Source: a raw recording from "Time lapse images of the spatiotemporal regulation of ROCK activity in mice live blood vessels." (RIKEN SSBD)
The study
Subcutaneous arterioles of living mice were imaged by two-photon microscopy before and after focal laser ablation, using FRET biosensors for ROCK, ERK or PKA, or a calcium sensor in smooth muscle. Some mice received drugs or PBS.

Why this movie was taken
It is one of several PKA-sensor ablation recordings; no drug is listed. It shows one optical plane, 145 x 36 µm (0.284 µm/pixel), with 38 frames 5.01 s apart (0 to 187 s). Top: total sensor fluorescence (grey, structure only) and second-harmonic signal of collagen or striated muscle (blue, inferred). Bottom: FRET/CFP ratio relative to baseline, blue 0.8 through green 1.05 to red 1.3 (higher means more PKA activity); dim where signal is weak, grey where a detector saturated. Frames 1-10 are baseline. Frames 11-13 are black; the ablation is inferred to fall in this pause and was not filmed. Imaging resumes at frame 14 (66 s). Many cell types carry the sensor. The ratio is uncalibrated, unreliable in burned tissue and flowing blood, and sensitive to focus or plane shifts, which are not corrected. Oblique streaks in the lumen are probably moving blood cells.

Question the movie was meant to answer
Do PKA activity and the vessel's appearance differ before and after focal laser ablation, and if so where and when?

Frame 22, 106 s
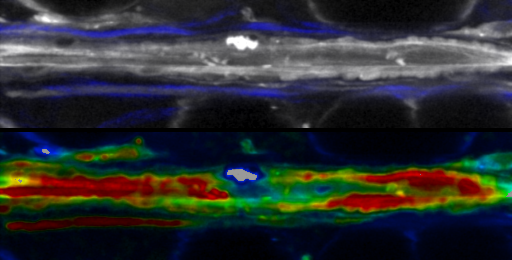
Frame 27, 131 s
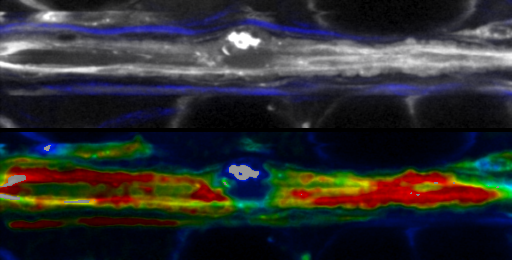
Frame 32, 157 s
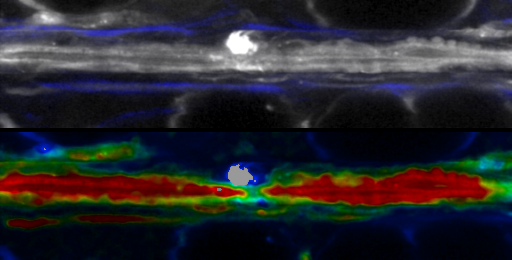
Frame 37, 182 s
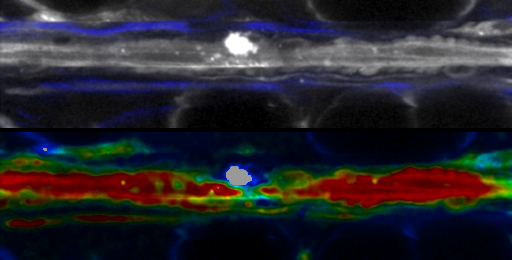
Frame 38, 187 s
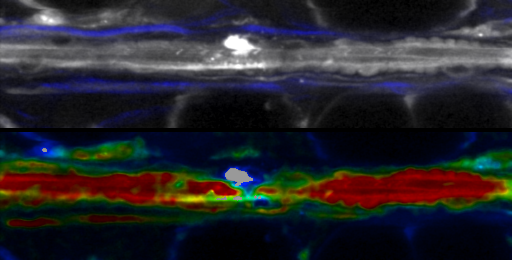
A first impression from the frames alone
PKA readout fills in toward the wound, not away from it. Seen: from about 106 to 136 s the outer part of the far flank already reads high while the 20-25 µm next to the wound stays intermediate. Between 136 and 157 s that stretch becomes high, last of all beside the low waist. The walls there already met by about 131 s, so lumen closure alone does not explain the later rise. The near flank also keeps an intermediate stretch beside the wound until about 142 s. Inference: a signal released at the lesion and spreading outward should reach this wall first. A late inward fill suggests that injured cells are refractory, that ATP or cAMP recovers slowly near the burn, or that a local inhibitory mediator (for example a Gi-coupled platelet product) fades. Plane shift and a few saturated pixels at 136 s are alternatives.

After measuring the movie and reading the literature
PKA rises later beside the wound, on some flanks
After a laser wound to a small artery, the PKA sensor reading on two of four wall flanks rose later close to the wound than 30-40 µm away, but the most striking late fill-in happened as the vessel closed and the image plane grazed its wall, and no cause was tested.

Tests that could not be run come first: no dead-sensor movie, no volume imaging and no drug movie addresses this, so no cause can be assigned. One test came out against the finding: the near flank of this vessel shows no inward order.

A signal released at a burn might be expected to reach the nearest wall first. On 2 of 4 flanks, in the two movies of four that respond strongly, it does not look that way. Here, on the far flank, bright wall pixels reach half of their rise at 80 s at 33 µm from the lesion and 115 s at 11 µm. At 106 s, before the lumen closes, they read 1.30 at 33 µm and 1.06 at 11 µm. In a second movie the far flank reads 1.29 at 28-37 µm and 1.06 at 14 µm in frame 24, with few pixels masked and blood flowing.

The step the first reader singled out, 136-157 s, is a different matter. It lies in the middle of the vessel, and the outer rows hardly rise. The walls had not met by 131 s: a slit lumen is visible at frames 26-27 and goes at 28-30, when the plane turns en face to the wall. At frame 28 the vessel image decorrelates while the background does not. Closure and a grazing plane are the likely cause.

Could imaging geometry produce the earlier lag too? Partly. This stretch ballooned after the burn, and plasma light could dilute the wall. Subtracting half of the lumen light shrinks the half-rise lag to 10 s except at 11 µm, but the delay in reaching 1.15 remains, 75 s against 120 s. That correction is approximate, from 8-bit, smoothed, single-plane frames.

Other measures are mixed. At 1.25 there is no significant order, and none along the upper ridge; the lower ridge lags inward. An outer-wall strip looks flat, but its lower half also missed a gradient seen elsewhere, so it is weak evidence. The rise also spreads outward, to 110 s at 67 µm on the near side, and a patch 12 µm from the wound is high by 85 s. So this is not a simple front toward the wound; it starts in patches about 35-45 µm away and extends both ways.

I put 40-45% on a true cellular delay near the wound. The nearest paper I opened found neighbours' cAMP changes weakening with distance in cultured epithelium; a later rise nearest a wound in a living artery was not found in print, and no source paper was found.

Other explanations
(a) Geometry alone: the stretch is ballooned and plasma-filled after the burn, so dilution lowers the reading until it closes. For: lumen reading rises in parallel from about 0.87 to 1.1; half-rise lag shrinks with subtraction. Against: the 1.15 lag persists, and the other movie's lag occurs with an open lumen; a thin, partly out-of-plane wall there is still possible. About 30%.

(b) Cell-to-cell patchiness that happens to look ordered. For: near flank unordered, hot patches, bins not independent, 2 of 4 flanks. About 15%.

(c) Contraction sets PKA: ballooned wall lags clamped wall. For: balloon and clamp map onto late and early here. Against: clamped wall read only about 1.0-1.15 at f14; 1.25-crossing did not track closure (rho 0.10, n=5). About 7%.

(d) Halo of the low-ratio clump (only x below about 270), or saturation and clipping at 1.3 (far-flank onset at 66-76 s is uncertain). About 3%.

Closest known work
Nearest opened: PMC5769656 (passages). Wounding an MDCK cell changes cAMP in neighbours by purinergic signalling, with changes that gradually decrease with distance. Same: cAMP-pathway response around a wound. Differs: cultured epithelium, cAMP sensor, strongest near the wound. What would be new: a later rise nearest the wound, in an artery wall in vivo, if real.

PMC7383902 (passages): review of two-photon FRET mice; reports Hiratsuka et al. 2017 (not opened) seeing PKA and ERK activation in platelets during thrombus formation. Differs: platelets, not wall timing.

PMC13616743 and PMC4196583 (search abstracts only): cGMP FRET in arterioles in vivo; no lesion gradient mentioned.

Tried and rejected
My first draft called the finding an artefact; the lumen-light subtraction and the close look at 200626_004 went against that, so it was withdrawn. First kymograph bands (y 60-105) missed the constricted vessel. In a check, 65 s crossings in bins with saturated early frames are a fill artefact and were not used. The outer-strip null was downgraded because its lower strip failed its own positive control. Timing against closure was uninformative (rho 0.10, n=5). A wider saturation mask left the 200626_004 lag in place.

